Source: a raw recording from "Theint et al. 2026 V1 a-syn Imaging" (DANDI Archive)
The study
Lewy body dementias involve alpha-synuclein aggregates in cortical neurons and impaired visual perception. Thy1-jRGECO1a mice were injected in primary visual cortex (V1) with alpha-synuclein pre-formed fibrils, which seed aggregates, or a control solution, then imaged awake through a cranial window over the following months.

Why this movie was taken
It is one of many recordings collected to compare spontaneous and visually evoked activity. This mouse, head-fixed, views gratings 2 months after injection; which injection it got is not stated. Two-photon imaging of upper-layer V1; jRGECO1a brightens when neurons and their processes fire and does not report aggregates. Left: fluorescence. Right: dF/F against each pixel's 30th percentile in this clip, black 0%, white +104%, smoothed, dim pixels damped; faint flickering grain is photon noise. By protocol, gratings in one of 8 directions appear to the opposite eye for 1 s, with 3 s gray between; onsets and directions are not in the file. Clip 0-59.6 s, 150 frames, each averaging 4 raw frames (10 Hz), so 0.4 s apart; excerpt of a longer recording. Pixels 1.1 µm. Aligned sideways; motion in depth and bleaching uncorrected.

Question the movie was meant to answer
Which neurons or processes in this V1 field change fluorescence during grating viewing, when, and how strongly?

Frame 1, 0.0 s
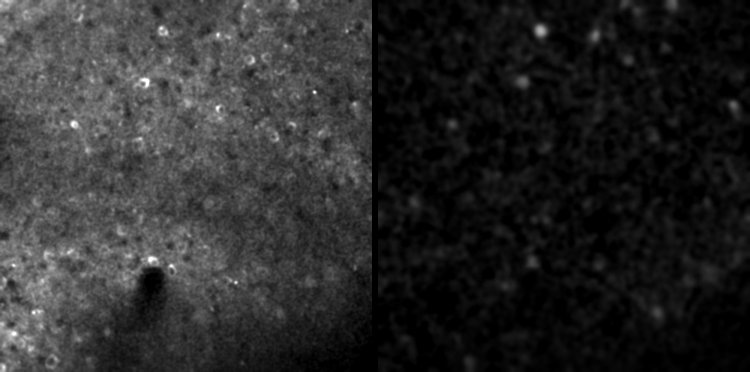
The field is upper-layer V1 in an awake mouse, where Thy1-driven jRGECO1a fills mainly excitatory pyramidal neurons. Cell bodies show as small rings because the sensor is largely kept out of the nucleus, while the grainy glow between them is neuropil, the packed dendrites and axons of many cells. A dark, unlabelled gap with a shadow below the field's centre is probably a blood vessel. When a neuron fires, calcium enters through voltage-gated channels, the sensor brightens within a fraction of a second, and the signal decays more slowly as calcium is pumped out, so each response outlasts its spikes. Mouse V1 neurons are often tuned to orientation or direction, so each grating should recruit a different sparse subset. The experiment asks whether seeded alpha-synuclein disturbs such responses; this clip alone cannot say, since the injection is unknown.

At this moment the network is mostly near baseline. A handful of scattered somata are raised, most strongly one ringed cell in the upper field, with weaker rises in several others, including a cell beside the vessel, while the neuropil shows no coordinated rise. These may be the tails of earlier firing or spontaneous activity. Several cells with bright resting fluorescence show little dF/F, so resting brightness is no guide to firing.

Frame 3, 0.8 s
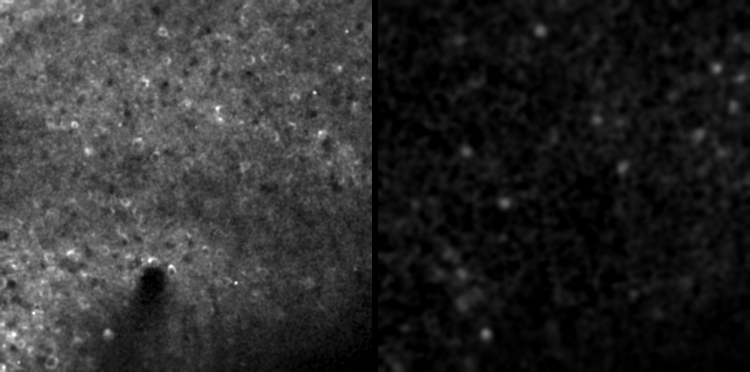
The active set turns over within 0.8 s: some neurons that were active at the start relax while a different sparse group begins to signal. The strongest cell in the upper field fades steadily, from about +63% to +48% and +37%, and the cell beside the vessel drops back to baseline. In other Thy1-jRGECO1a mice the sensor's half-decay in V1 was only about 0.15 s (PMC6181368), so the slow fade probably means that this cell is still firing at a falling rate, while the vessel-edge cell has simply cleared its calcium. Recruitment is staggered. A cell near the centre and two near the upper right margin are already raised at 0.4 s, and one of those two strengthens further by 0.8 s. Several others appear mainly in the second step, including a soma in the lower left that also brightens clearly in raw fluorescence. One margin cell stays raised throughout.

The new rises are modest, scattered and without a neuropil-wide increase, which fits individual neurons firing rather than a synchronous network event. They could be the start of a grating response or ongoing spontaneous firing; without the onsets I cannot tell.

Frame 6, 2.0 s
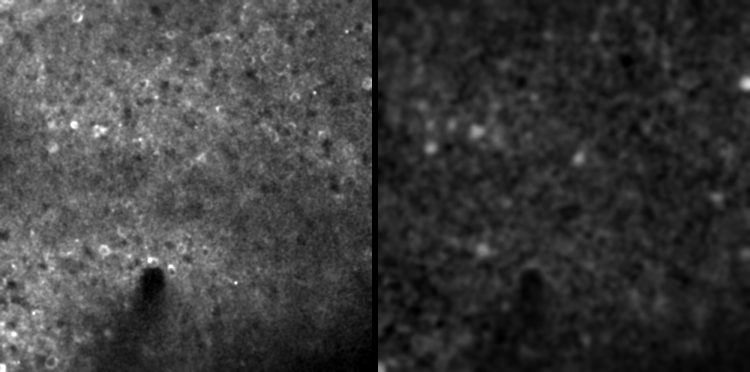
The active set turns over again, this time with a broad neuropil rise. At 1.2 s two somata in the upper right peak near +55 to +65%, one of them already raised at 0.8 s; they then decline in steps, still above the neuropil at 1.6 s and close to it by 2.0 s. At 1.6 s a new set appears almost together: a triangular soma and a neighbour in the upper left, both reaching +65 to +75%, a cell near the centre, one to the left of the vessel and one at the right margin. At 2.0 s these remain raised, most slightly weaker and the margin cell stronger, while the neuropil partly subsides.

A shared rise in many dendrites and axons, with a few strongly active somata, fits a common input recruiting a sparse ensemble, either a grating or an arousal change; without onsets I cannot choose. In other mice, V1 neuropil answers drifting gratings more reliably than neighbouring somata do (PMC5519560). The vessel and the dark, unlabelled nuclei keep their places while the rings brighten and fade, so the exchange is mainly firing rather than a change of focal plane. A signal can also fall a long way within one 0.4 s step, because Thy1-jRGECO1a half-decays in about 0.15 s (PMC6181368).

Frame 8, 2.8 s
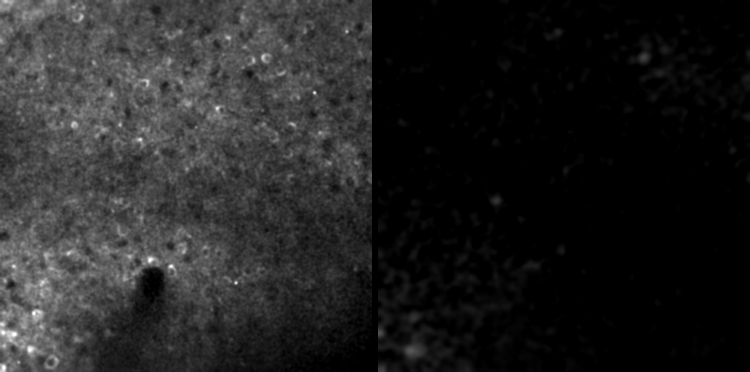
The network falls quiet almost everywhere as the shared activation ends. At 2.4 s the ensemble was already winding down: the triangular upper-left soma weakened to about half its peak while a soma beside it and another above it rose. The cell left of the vessel dropped as one up and to its right appeared, and a few upper-right somata brightened. By 2.8 s nearly every soma and most of the neuropil lie at or below baseline, with faint signal left mainly in the lower-left and upper-right corners.

The fall is fast but not too fast for calcium clearance: with a half-decay near 0.15 s in Thy1-jRGECO1a V1 neurons (PMC6181368), less than a fifth of a signal should survive a 0.4 s step once firing stops. The vessel and unlabelled nuclei show the same pattern as during the activation, which argues against a large depth shift. Fluorescence over the upper field sits about 3% under the clip's 30th-percentile baseline while the lower-left corner stays about 5% above it. That small, uneven undershoot may reflect more blood absorbing light: in mice with an activity-independent label, gratings alone lower V1 fluorescence (PMC12119086).

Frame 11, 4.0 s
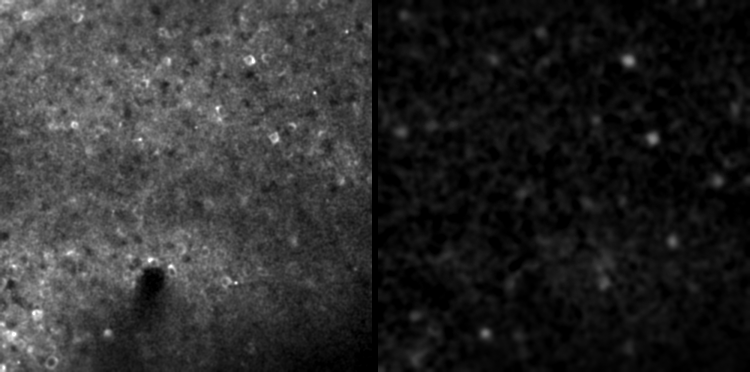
The field comes out of its quiet spell as a sparse set of neurons starts to fire and the neuropil returns slowly to baseline. At 3.2 s nearly all somata and neuropil still sit at or below baseline, apart from weak signal in the lower left and one upper-right soma. Neuropil then climbs gradually across the field, by about 4% at 3.6 s and a further 5% at 4.0 s, without a surge.

The most convincing activity is in somata that stay raised or grow. One beside the vessel's shadow reaches about +35% at 3.6 s and holds at 4.0 s; it was also active around 0.8-1.2 s. An upper-right soma strengthens from +22% to +51% as its ringed neighbour fades. Another below that pair goes from baseline to +44% only at 4.0 s, with weaker rises toward the right side. This staggered, scattered recruitment fits individual neurons firing on their own schedules, perhaps spontaneously or with different preferences for what the mouse sees.

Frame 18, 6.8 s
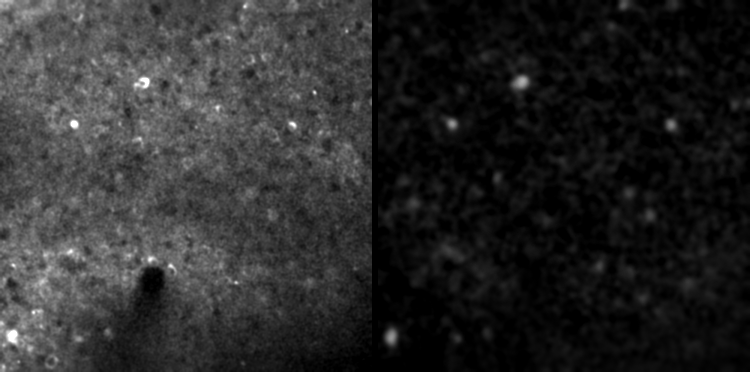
The network goes through a brief, broad activation, and a few neurons keep signalling after it passes. Through 4.8 s activity stays sparse, with the soma beside the vessel's shadow strengthening to about +68%. From 5.2 s the neuropil brightens across most of the field, peaking at 5.6 s, and scattered somata rise, most strongly a ringed cell in the upper left at about +95%; the cell beside the shadow fades over the same two steps. The neuropil partly subsides at 6.0 s and is near baseline by 6.4 s.

This surge peaks 4.0 s after the one at 1.6 s, matching the grating cycle, so shared visual input is now the leading explanation. Two surges cannot establish it.

The clearest individual response is in the lower-left corner, where a soma brightens strongly at 6.0 s, peaks near 6.4 s as neuropil falls, and has halved by 6.8 s. That course fits a spike burst followed by calcium clearance. The upper-left cell stays raised near +50% and strengthens again at 6.8 s, when two other somata brighten, probably from further firing.

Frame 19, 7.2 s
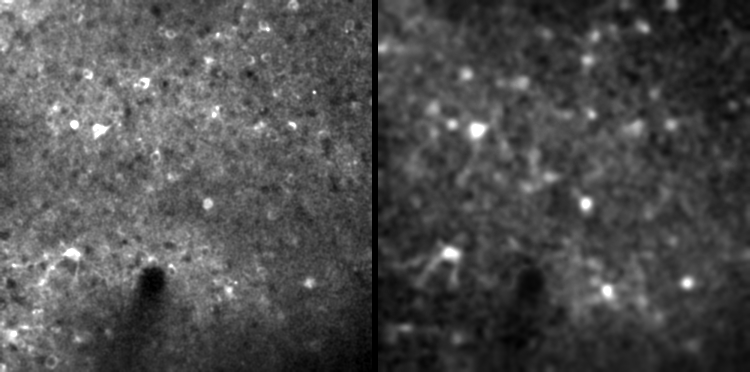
The network fires in its strongest and most widespread activation so far. Within 0.4 s neuropil rises across nearly the whole field, while the unlabelled vessel stays dark, and several somata that were near baseline reach the top of the dF/F scale. These include the triangular cell in the upper left, a cell in the lower left, one near the centre and two to the right of the vessel. The upper-left and lower-left cells also reveal dendrites, as expected if spikes propagate back from the soma and open calcium channels along them.

Bright cells, unlabelled nuclei and the vessel edge stay put in raw fluorescence, so the rings that newly stand out are neurons filling with calcium rather than cells moving into focus. The lower-left corner soma, which fired at 6.0-6.4 s, continues to decay and takes no part.

This surge comes only 1.6 s after the last, so it falls outside the 4 s spacing of the two earlier ones. A spontaneous network event, or a change in arousal or movement, is therefore a more likely trigger than a new grating, though a late response to the previous one is possible.

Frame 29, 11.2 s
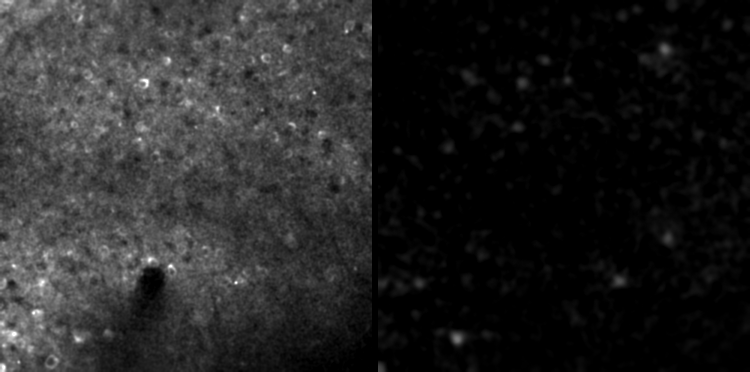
The network comes down from the 7.2 s surge, and the strongest neurons do so in a graded way. The triangular upper-left, lower-left and central somata stay high at 7.6 s, weaken through 8.0 and 8.4 s, and are near baseline by 9.2 s. Since Thy1-jRGECO1a half-decays in about 0.15 s (PMC6181368), signals that last this long probably mean that spiking tapered off rather than stopped at once. Neuropil and the visible dendrites fade earlier; thin processes have more membrane per volume and often clear calcium faster.

The neuropil then rises again, more modestly, at 9.2-9.6 s. It peaks 4.0 s after the 5.6 s surge and 8.0 s after the first, so the grating-like beat continues in spite of the extra surge between. A small upper-left group, including the triangular soma, joins it weakly at 9.6-10.0 s.

One neuron near the lower-left corner responds far more: it is at about +71% by 9.6 s, reaches the top of the scale at 10.0-10.4 s with a process apparently lit beside it, and falls to about +40% at 10.8-11.2 s, a burst with some continued firing. Neuropil dips at 8.4 and 11.2 s mark the quiet gaps between shared activations.

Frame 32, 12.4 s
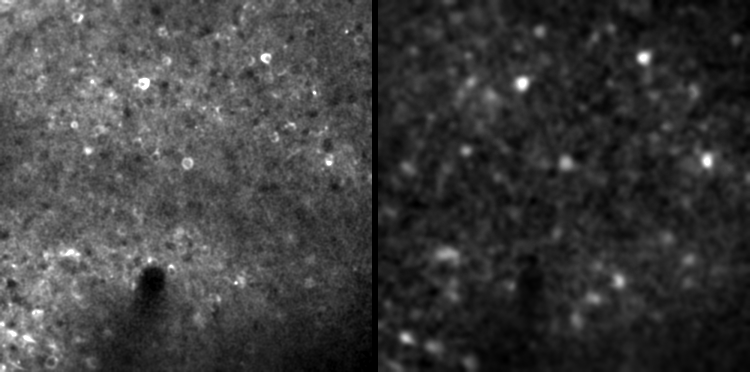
The network swings out of its quiet gap into another broad activation, then individual neurons take over at different times. By 11.6 s neuropil has risen across most of the field, strongest in the upper left at first, and it stays raised through 12.4 s.

The upper-left ringed neuron gives the firmest evidence of firing: its ring is already sharp at 11.2 s and only weakly raised at 11.6 s, yet its dF/F surges to the top of the scale at 12.0 s and holds at 12.4 s. Oblique processes near it brighten at 12.0 s and then fade, probably dendrites. A soma right of the vessel is bright from 11.6 s and weakens slightly by 12.4 s, so it probably keeps firing.

In the upper-right pair, one cell is bright at 11.6 s and its neighbour at 12.4 s. The first falls from about +94% to +45% to +18%, a halving per 0.4 s that calcium clearance can easily produce, so the two cells fire in turn. A right-margin soma also rises strongly at 12.4 s.

This activation begins about 2 s after the 9.6 s neuropil peak, midway through the 4 s beat set by 1.6, 5.6 and 9.6 s. Like the 7.2 s surge it may be spontaneous or arousal-driven, or a delayed response to the end of a grating.

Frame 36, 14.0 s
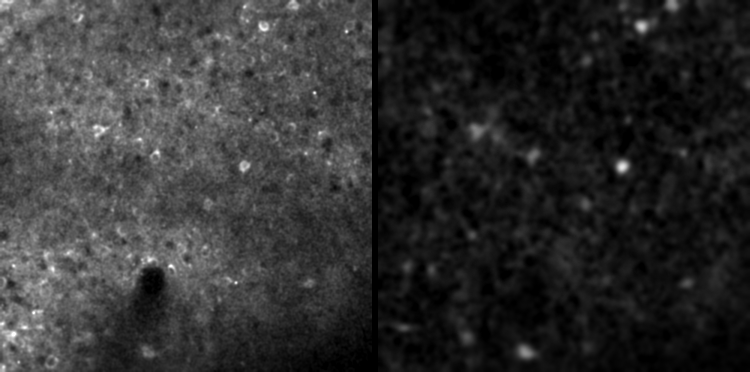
The broad activation ends, and the active set turns over almost completely as another shared rise arrives. Neuropil drops by 12.8 s while the upper-left and right-margin neurons stay above +90%, so their firing outlasts the shared surge. The upper-right and central cells weaken in step with it. The upper-left cell then falls to about +38% at 13.2 s and +19% at 13.6 s. The right-margin cell holds until 13.2 s and falls by half at each of the next two steps. Both courses fit calcium clearance after firing stops.

Different neurons then take over. A soma right of centre appears at 13.2 s, peaks at the top of the scale at 13.6 s and is partly down at 14.0 s, which fits a short burst. Somata at the upper margin and below the vessel join it at 13.6 s, together with a neuropil rise. A weak upper-left group, perhaps including dendrites, persists at 14.0 s.

This rise peaks 4.0 s after the one at 9.6 s, the fourth on the same beat, which makes gratings the likely drive. The soma right of centre was nearly silent in the three before, as expected if it prefers a direction not shown then. Unlabelled nuclei keep their pattern through the exchange, so neurons changing activity explain it better than refocusing.

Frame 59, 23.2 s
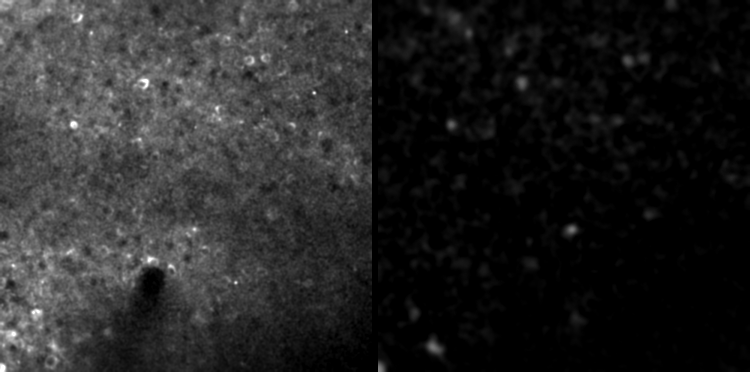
The network keeps alternating between shared rises and quiet gaps, and each rise recruits different neurons. After a lull at 14.4-15.2 s, one upper-left soma climbs steadily to the top of the scale by 16.8 s while the neuropil around it is still low. Neuropil then surges at 17.6 s, among the strongest so far and 4.0 s after the 13.6 s rise, and a neighbouring soma reaches the top of the scale at 17.6-18.0 s. From 18.8 to 20.0 s most somata and neuropil sit at or below baseline.

At 20.4 s neuropil rises again, mainly in the upper left, and two neurons reach the top of the scale: one at the vessel's upper edge, and the lower-left soma that fired at 10.0 s. A second neuropil rise follows at 21.2 s, close to the 4 s beat. The vessel-edge cell stays bright until 21.2 s, then falls to about +54% and +22% while the vessel beside it stays in place. That graded fall fits calcium clearance after a burst, with a little continued firing to 22.4 s.

Two upper-left somata, one of them the ringed cell that fired at 12.0 s, strengthen at 22.8 s and weaken by 23.2 s as neuropil drops again. The ringed cell rises both on and off the shared beat, so part of its firing is probably spontaneous. A soma above and right of the vessel rises last.

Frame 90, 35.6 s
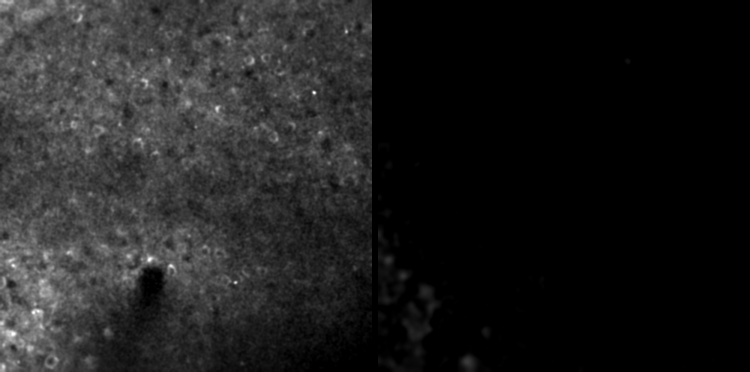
The network responds to three further beats, and for the first time an earlier ensemble returns. Shared neuropil rises peak at 25.6 and 29.2 s; the triangular upper-left soma joins the first at about +60%, and at 29.6 s the soma right of centre that fired at 13.6 s fires again. Between beats firing is sparse. An upper-right soma jumps to about +89% at 31.6 s and decays to +43% and +17%, as clearance predicts. One right of centre peaks at 32.4-32.8 s, one right of the vessel at 32.8 s, then one near the right margin at 33.2 s as neuropil starts to rise.

Neuropil peaks at 33.2-34.0 s. The triangular soma climbs to about +71% at 34.0 s, brightens in raw fluorescence too, and stays raised at 34.4 s. Its left-hand neighbour and the right-margin cell rise with it, the same group that fired together at 1.6-2.0 s. Eight gratings 4 s apart take 32 s, so this return is what a repeating sequence of eight directions would give.

By 35.2-35.6 s nearly all that signal is gone, about a second after firing stopped, while lower-left patches stay raised. Unlabelled nuclei look unchanged, so quieting is likelier than an optical shift. Fluorescence falls about 10% under baseline over the upper field; bleaching and the blood-volume change that gratings cause (PMC12119086) might add to that.

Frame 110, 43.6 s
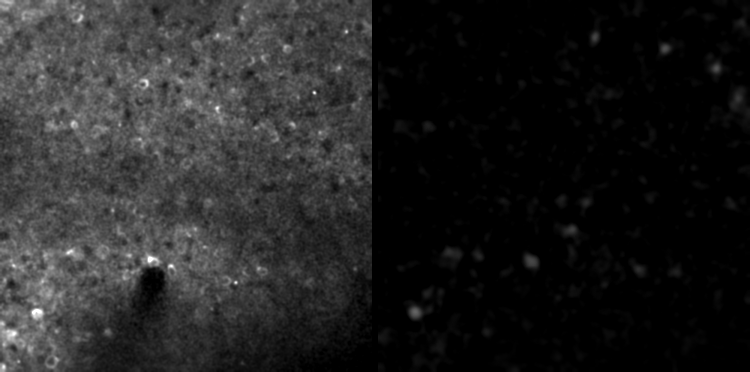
The network keeps to the same beat, with modest shared rises and a few strong neurons. Neuropil recovers from the 35.6 s low and rises at 37.2 s, about 4 s after the last, then falls again by 39.2 s with the same cells and nuclei still in place. It brightens briefly at 40.0 s, off the beat, and again at 41.2-41.6 s on it, both less than in the 7.2 s surge.

A neuron near the upper-left margin gives the clearest response: its soma is in view at 40.8 s with modest dF/F, brightens strongly in raw fluorescence at 41.6 s, peaks near +89% at 42.0 s as neuropil falls, and is down to about +33% at 42.4 s. The lower-left soma that burst at 9.6-10.4 s also rises abruptly at 41.6 s, to about +56%, and declines over the next 0.8 s. Its return 32 s later, like that of the 1.6-2.0 s group at 34.0 s, fits a repeating sequence of eight gratings, although this cell also fired at 20.4 s.

Most other signal is lost at 42.4 s while the lower-left tissue stays raised, so that region probably relaxes later than the rest. At 43.6 s a lower-left soma that was active around 40.8 s is raised again, along with the vessel-edge cell, probably through renewed firing.

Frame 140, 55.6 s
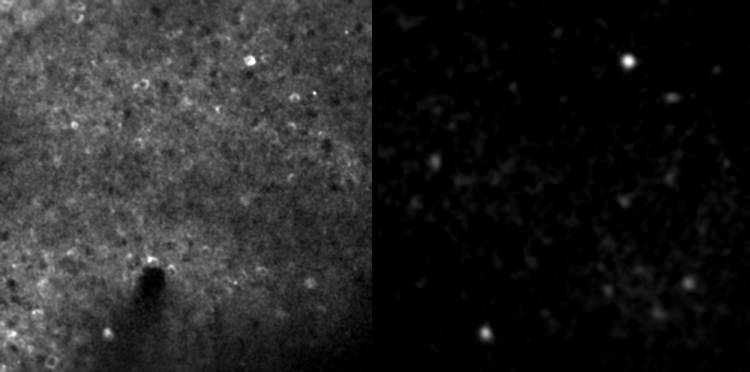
Shared activations continue on the 4 s beat and bring back a whole ensemble seen before. At 45.2-45.6 s neuropil rises, and the soma right of centre, the one at the upper margin and the one below the vessel brighten together, as they did at 13.6 s. The same three neurons firing together 32 s apart is strong support for a repeated grating. Another broad rise follows at 49.2-49.6 s.

A weaker activation starts at 52.0 s, ahead of the beat, and lasts with a dip to a second peak at 53.2 s. A lower-left soma lights up with radiating processes at 52.0 s, probably dendrites invaded by spikes. Somata at and right of the centre peak at 52.8 s; the central one remains raised until 54.0 s.

An upper-right soma fires longest: it is weakly raised at 51.6 s, stays above +60% from 52.0 s, peaks near +100% at 53.6 s, and falls through +43% at 54.4 s to about +11% at 54.8 s, before a smaller second rise at 55.2 s. It is still signalling at 54.4 s, when neuropil has already fallen below baseline, so cells leave the activation at different times.

A nearby upper-field soma peaks at 53.2 s, decays by 54.0 s, then surges again at 55.6 s with little neuropil rise, probably a second burst. The soma beside the vessel's shadow, bright at 51.6 s, fires again at 55.2-55.6 s.

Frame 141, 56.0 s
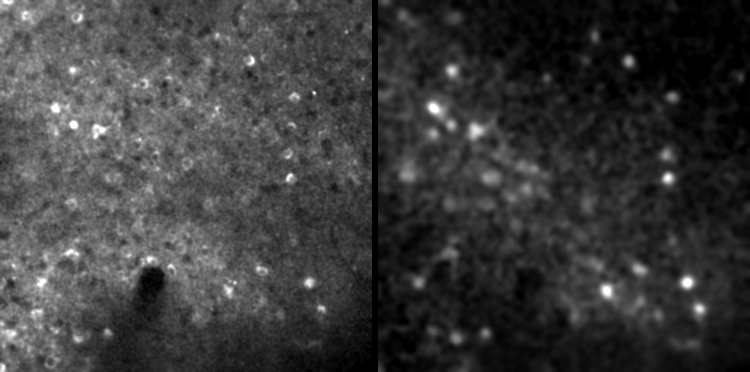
The network moves from near silence into another broad activation within 0.4 s. Neuropil rises mainly across the upper left, centre and lower right, while the vessel stays dark and the upper right changes least. That patchiness probably reflects input or recurrent activity concentrated in part of the field, since unlabelled nuclei keep their pattern.

The firmest recruit is a soma to the right of the vessel, near the lower right: it was already weakly raised at 55.6 s, and now reaches the top of the scale, with raw fluorescence nearly doubling. The triangular upper-left soma lights up with a process, and a lower-left soma again shows radiating processes, as expected if spikes invade dendrites. The brightest upper-left cell goes from near baseline to the top of the scale in one step. All four also fired in the 7.2 s surge, so these two events share a core of neurons.

The upper-field and vessel-shadow somata weaken as the others rise, as their calcium clears. The surge comes 2.8 s after the 53.2 s neuropil peak, ahead of the 4 s beat. Like the one at 7.2 s it is therefore more likely spontaneous or arousal-driven than a grating response, though a delayed effect of the last grating is possible.

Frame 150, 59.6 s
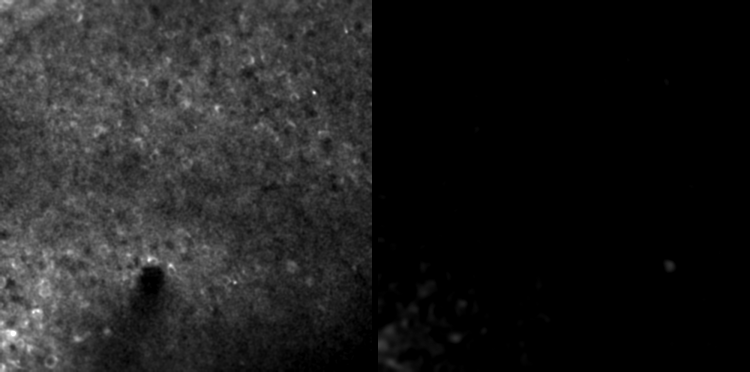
Neurons recruited by the surge hand over to an on-beat activation, and then the whole field falls quiet. Neuropil subsides by 56.8 s and rises again to a peak at 57.6 s, almost as strong as at 56.0 s and about 4 s after the 53.2 s rise. The soma near the lower right weakens steadily from 56.4 to 57.6 s, as firing tapers and calcium clears. The vessel-edge soma rises at 56.8 s, peaks near +90% at 57.2 s with a lit process and halves by 57.6 s, probably after a burst. The triangular upper-left soma falls to about +30% at 56.8 s, then fires again and reaches the top of the scale at 57.6 s. It also fired at 25.6 s, 32 s earlier, so this second burst is probably its response to a repeated grating.

By 58.4 s only weak remnants persist, mainly the triangular soma and an arching process in the lower-left corner, probably a dendrite or axon. By 59.2-59.6 s fluorescence is about 12% below baseline over the upper field but near baseline in the lower-left corner. Calcium clearance explains the loss of signal; the undershoot may include bleaching, which is uncorrected, and extra blood absorbing light. The pattern of unlabelled nuclei is less well matched in the last frame, so a slight tissue movement probably adds to its darkness.

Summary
Excitatory neurons in upper-layer V1 fire in sparse groups on a regular beat. Shared neuropil rises recur about every 4 s, near 1.6, 5.6, 9.6, 13.6, 17.6, 21.2, 25.6, 29.2, 33.6, 37.2, 41.4, 45.2, 49.2, 53.2 and 57.6 s, the interval at which gratings are shown. Two black-screen recordings of the same mouse lack this beat, while grating recordings of two other mice show it. Different somata lead each rise, and whole ensembles return 32 s later, the time eight gratings take. Extra activations fall between beats, including 7.2 s, the strongest of all, 11.6-12.4, 20.4 and 56.0 s. Between rises dF/F drops to or below baseline. Thy1-jRGECO1a half-decays in about 0.15 s in V1 of anaesthetised mice (PMC6181368), so calcium clearance can produce these drops within a few 0.4 s steps, and unlabelled nuclei look the same in low and high frames. The drops are therefore mainly the quiet gaps between activations. Bleaching and blood volume may deepen them, and a slight movement probably darkens the last frame. The movie shows no aggregates and cannot indicate which injection the mouse received.

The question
Largely answered, except for tuning. Scattered somata change most, often reaching the top of the +104% scale, while neuropil shows weaker, broader rises, roughly 5-25% in raw fluorescence on the beat and up to 40% in part of the field at 7.2 s. The best candidates for grating responses are cells that repeat after 32 s: the triangular upper-left soma (1.6 and 34.0 s, 10.0 and 41.6 s, 25.6 and 57.6 s), and a trio right of centre, at the upper margin and below the vessel (13.6 and 45.6 s). Other strong neurons fire off the beat or without a repeat: the upper-left ring at 12.0-12.8 s, the vessel-edge cell at 20.4-21.6 s, the upper-right soma at 52.0-54.4 s and the lower-right soma at 56.0-57.6 s. Without onsets and directions, no response can be assigned to a named grating, and tuning cannot be measured.

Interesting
1. The spatial pattern of on-beat activity matches the pattern 32 s later in all seven pairs that the clip allows, and no shuffle of trial order in 20,000 matched it as well. The eight directions were therefore probably shown in a fixed, repeating order. High confidence in the repeat, moderate in its cause. A weaker match at 16 s, as in the right-of-centre soma at 13.6, 29.6 and 45.6 s, could be opposite directions of one orientation. Low confidence. Test both against stimulus logs.

2. The off-beat surges at 7.2 and 56.0 s share several neurons, including the triangular soma and two right of the vessel, and have no 32 s partner. They may be spontaneous or arousal-driven events of a core ensemble. Moderate confidence that they are not direct grating responses, low for the cause. Test with pupil and running records and gray-screen recordings.

3. The deepest lows (35.6, 54.8 and 59.6 s) reach about 10-13% under baseline in the upper field, but much less in the lower left. In mice with an activity-independent label, gratings alone lower V1 fluorescence through blood-vessel changes (PMC12119086), which might add to a true fall in firing and slow bleaching. Low confidence. Test with an inert second fluorophore and vessel-diameter measurements.

